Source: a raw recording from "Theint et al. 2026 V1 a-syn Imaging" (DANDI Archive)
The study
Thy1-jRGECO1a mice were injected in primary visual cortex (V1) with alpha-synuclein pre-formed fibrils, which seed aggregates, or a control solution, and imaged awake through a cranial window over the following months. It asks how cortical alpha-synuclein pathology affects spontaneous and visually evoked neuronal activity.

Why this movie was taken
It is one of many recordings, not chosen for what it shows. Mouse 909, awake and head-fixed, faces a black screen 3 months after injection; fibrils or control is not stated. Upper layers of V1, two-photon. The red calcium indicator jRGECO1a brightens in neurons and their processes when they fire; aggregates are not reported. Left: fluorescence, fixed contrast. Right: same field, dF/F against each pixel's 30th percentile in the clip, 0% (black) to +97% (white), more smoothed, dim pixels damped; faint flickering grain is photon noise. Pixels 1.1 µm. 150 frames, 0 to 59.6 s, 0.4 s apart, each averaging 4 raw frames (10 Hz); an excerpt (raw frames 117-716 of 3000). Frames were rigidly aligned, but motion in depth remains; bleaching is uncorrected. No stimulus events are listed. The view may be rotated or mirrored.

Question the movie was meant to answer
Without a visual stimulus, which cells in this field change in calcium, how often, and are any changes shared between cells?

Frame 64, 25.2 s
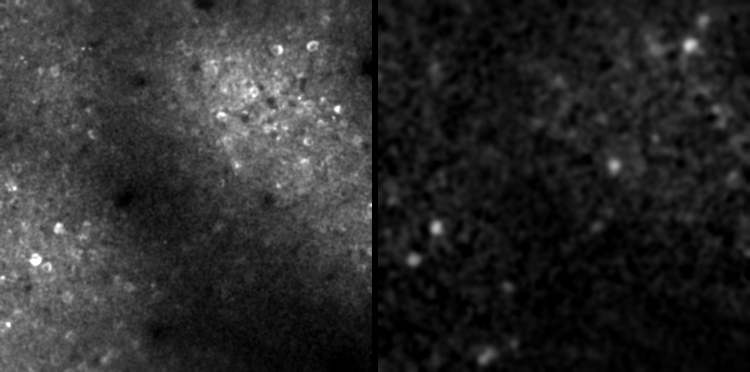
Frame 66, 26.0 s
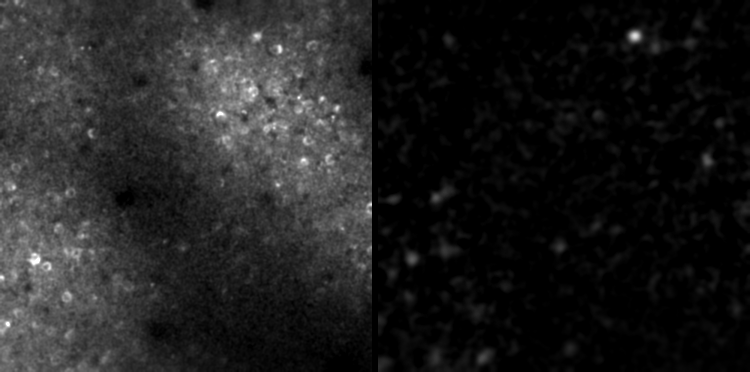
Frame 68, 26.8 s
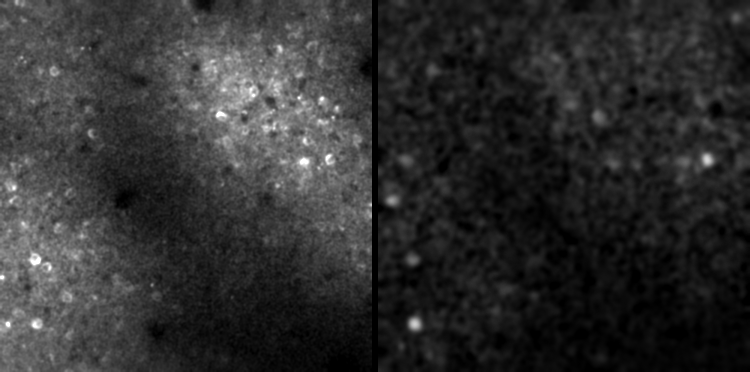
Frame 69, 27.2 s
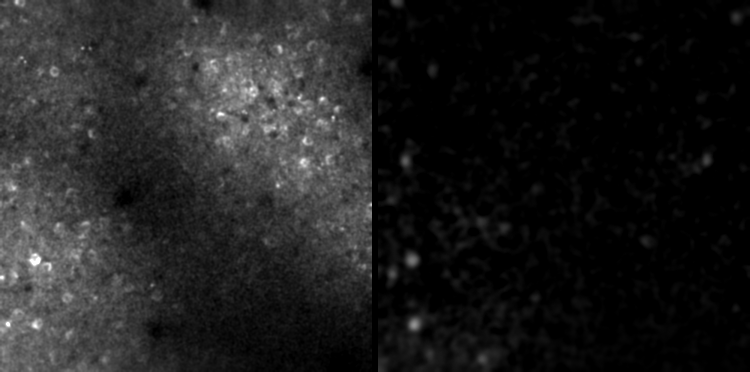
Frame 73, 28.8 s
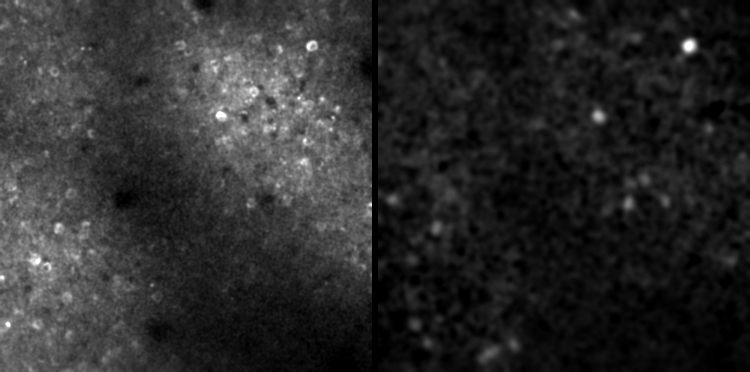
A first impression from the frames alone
One set of neurons returns at graded strength: two large spells, with faint partial versions at 20.4, 31.6 and 56.0 s. Seen in frames: much of the same set is active at 21.6-22.4 s and 49.2-51.2 s. Subsets seem to recur weakly on nearly dark neuropil. At 20.4 and 31.6 s the outer patch soma rises with somata across the band. At 56.0 s the outer soma, an adjacent upper outer soma, the central patch soma and a soma across the band reappear at the positions they held at 50.8 s. The notes treat the 56 s events as separate repeats, not as a small version of the set. Inference: this could be partial reactivation of an ensemble by common input, with a short-lived after-echo. The main rival is a focal plane that returns to one depth and re-exposes the same cells: the tissue looked displaced in both large spells and moved at 30.8-31.2 s. Spontaneous ensembles are known in V1, so the graded echo and its link to movement are the less expected part.

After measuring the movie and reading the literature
Same neuron group fired together twice
In one minute of recording from an awake mouse's visual cortex, a scattered group of neurons lit up together twice with about half the same members, and three of them, active about a second before each burst, also lit up together once in between without most of the group following.

The tests that would settle this could not be run: the other 2400 raw frames, running and pupil records, and a second imaging plane are not available. What follows rests on one minute from one mouse of unknown treatment.

The first reader saw one set of neurons return twice strongly and three times faintly. The strong part holds. Of 249 active sites, 30 made up the spell at 49.6-51.2 s; 14 of those were among the 28 active at 21.6-23.2 s, where 3.4 would be expected. About half the set returned and half did not. The best-matching windows overlapped twice as much as shuffled traces allow.

The faint versions are different things. At 20.4 s the first spell is already beginning, and the second has a similar beginning at 48.4 s. The 31.6 s frame is the decay of an event at 31.2 s. At 56.0 s only set members are active, 4 of 4, but their transients are staggered and shifted traces do as well. The outer soma fires throughout and is a poor marker.

A narrower lead remains. Three sites, 118-249 um apart, are active 0.8-1.6 s before the bulk in 2 of 2 spells. At 31.2 s they rise together by 12-15 SD, while 25 of the 30 set sites stay below threshold. I made the rule after seeing this; its probability under shifts runs from 0.0007 to 0.36 with the settings. Other sites lead too, the second lead-in is weak, and 12 non-set sites are active at 31.2 s. That the trio starts anything is untested.

A returning focal plane is the main rival. Outside the cells the image changes alike in both spells, and that pattern also rises at 31.2 s. Quiet landmarks dim in spell 2 and partly in spell 1, so some axial movement is likely there. But filled somata, some with dendrites, brighten in place, peaks are staggered, and landmark brightness stays within 2 SD at the lead-ins, 31.2 s and 56 s. I infer that depth is not the main cause. A movement or arousal bout as trigger remains open.

None of 4 other movies gave a clear repeat, while 2 of 3 scorable ones also showed excess co-activity in sets picked this way. Averaging over 0.4 s hides finer order but cannot alone create the lead.

Recurring spontaneous V1 ensembles with changing membership are known (PMC8376248), and early cells with frequent failure to recall the set have been modelled (PMC10275485). The source paper could not be opened. This is a new case of a known kind, with a trio worth scoring in the full recording.

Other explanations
1. Focal plane returning to one depth: 0.1 as the whole cause, 0.4-0.5 that axial movement accompanies spell 2. FOR: frame similarity outside the sites fell to z -4.8 in spell 2 and -2.4 in spell 1; non-site change is alike in both spells (r 0.34, null SD 0.026; r 0.24 after masking the strongest pixels); its score is also high at 20.0 s (3.3), 48.4 s (3.6) and 31.2 s (3.1, the highest frame away from the spells); non-set sites change alike in both spells (rho 0.34) and some rings dim; 86 quiet landmarks dim 2-5 SD in spell 2 and up to 3 SD in spell 1, their changes correlating 0.39 (null SD 0.17); one component carries 85% of spell 2. Undetected weak cells, dendrites, neuropil or suppression could give many of these. AGAINST: filled somata, staggered peaks; landmark scatter in spell 1 inside null; landmark brightness within 2 SD at 20.0-21.2, 31.2, 31.6, 48.4, 48.8, 56.0 s. The test is coarse: a 1 px blur would cut landmarks by 25%.

2. Movement or arousal bout recruiting these cells: 0.5 as trigger, compatible with an ensemble. Untestable without behaviour. Non-set sites were slightly lower in spell 2 (z -0.47; other frames -0.32, SD 0.19), which is within noise.

3. Independent cells coinciding: <0.01 for the two spells, 0.1-0.2 for the trio at 31.2 s given the choices made, 0.6 for 56.0 s. All non-set sites pooled also exceed shifts, so some shared modulation is general.

4. Unlisted light or stimulus: 0.05.

5. Processing: the display's dF/F panel was not used for counts. Averaging 4 raw frames makes 'together' mean within 0.4 s and hides finer order; it cannot alone make a 0.8-1.6 s lead, but strong cells crossing threshold sooner could shorten or mimic part of one. The excerpt, 600 of 3000 raw frames, limits counts to two spells. Clipping lowers bright peaks.

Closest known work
Nearest: PMC8376248 (passages opened), Perez-Ortega et al. 2021. Same: spontaneous ensembles of layer 2/3 cells in awake mouse visual cortex recurring with partly changing membership, and cells correlated with locomotion. Differs: GCaMP, days to weeks, no lead cells or isolated lead event in the passages read. Left as new: only the trio lead.

PMC10275485 (passages opened), Baker and Gong 2023, a model of V1 layer 2/3. Same: early-firing cells in spontaneous ensemble events, and recall that often fails (about 15% success with two cells). Differs: simulation with stimulation; in one figure early pairs completed the pattern less well, against a simple leader reading.

PMC11015011 (passages opened): V1 ensembles with inactivated cells, stronger in running; visual stimulation.

PMC8643497 (passages opened): striatal fibrils raise whisking-related correlations in somatosensory cortex; no repeated set.

PMC8186908 (passages opened): all-or-none evoked responses in auditory cortex.

PMC4461687 (tried, not available).

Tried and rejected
- Duplicate or spliced frames: none, smallest frame difference 7 grey levels.
- Lateral motion: whole-frame <=0.4 px, regional <=0.2 px.
- Global brightness: the bright frames at 0-0.8 s have 14-21 active sites; windows starting there overlap the set by 0.
- Disc/annulus ratio traces, insensitive to uniform brightness, kept the trio at 20.0, 31.2 and 48.4-48.8 s.
- Coordinated after-echo at 56 s: not supported.
- Random 30-site set: no excess co-activity (p 0.13); all non-set sites pooled: excess.
- Removing axial motion as a rival: failed, landmarks do dim in the spells.

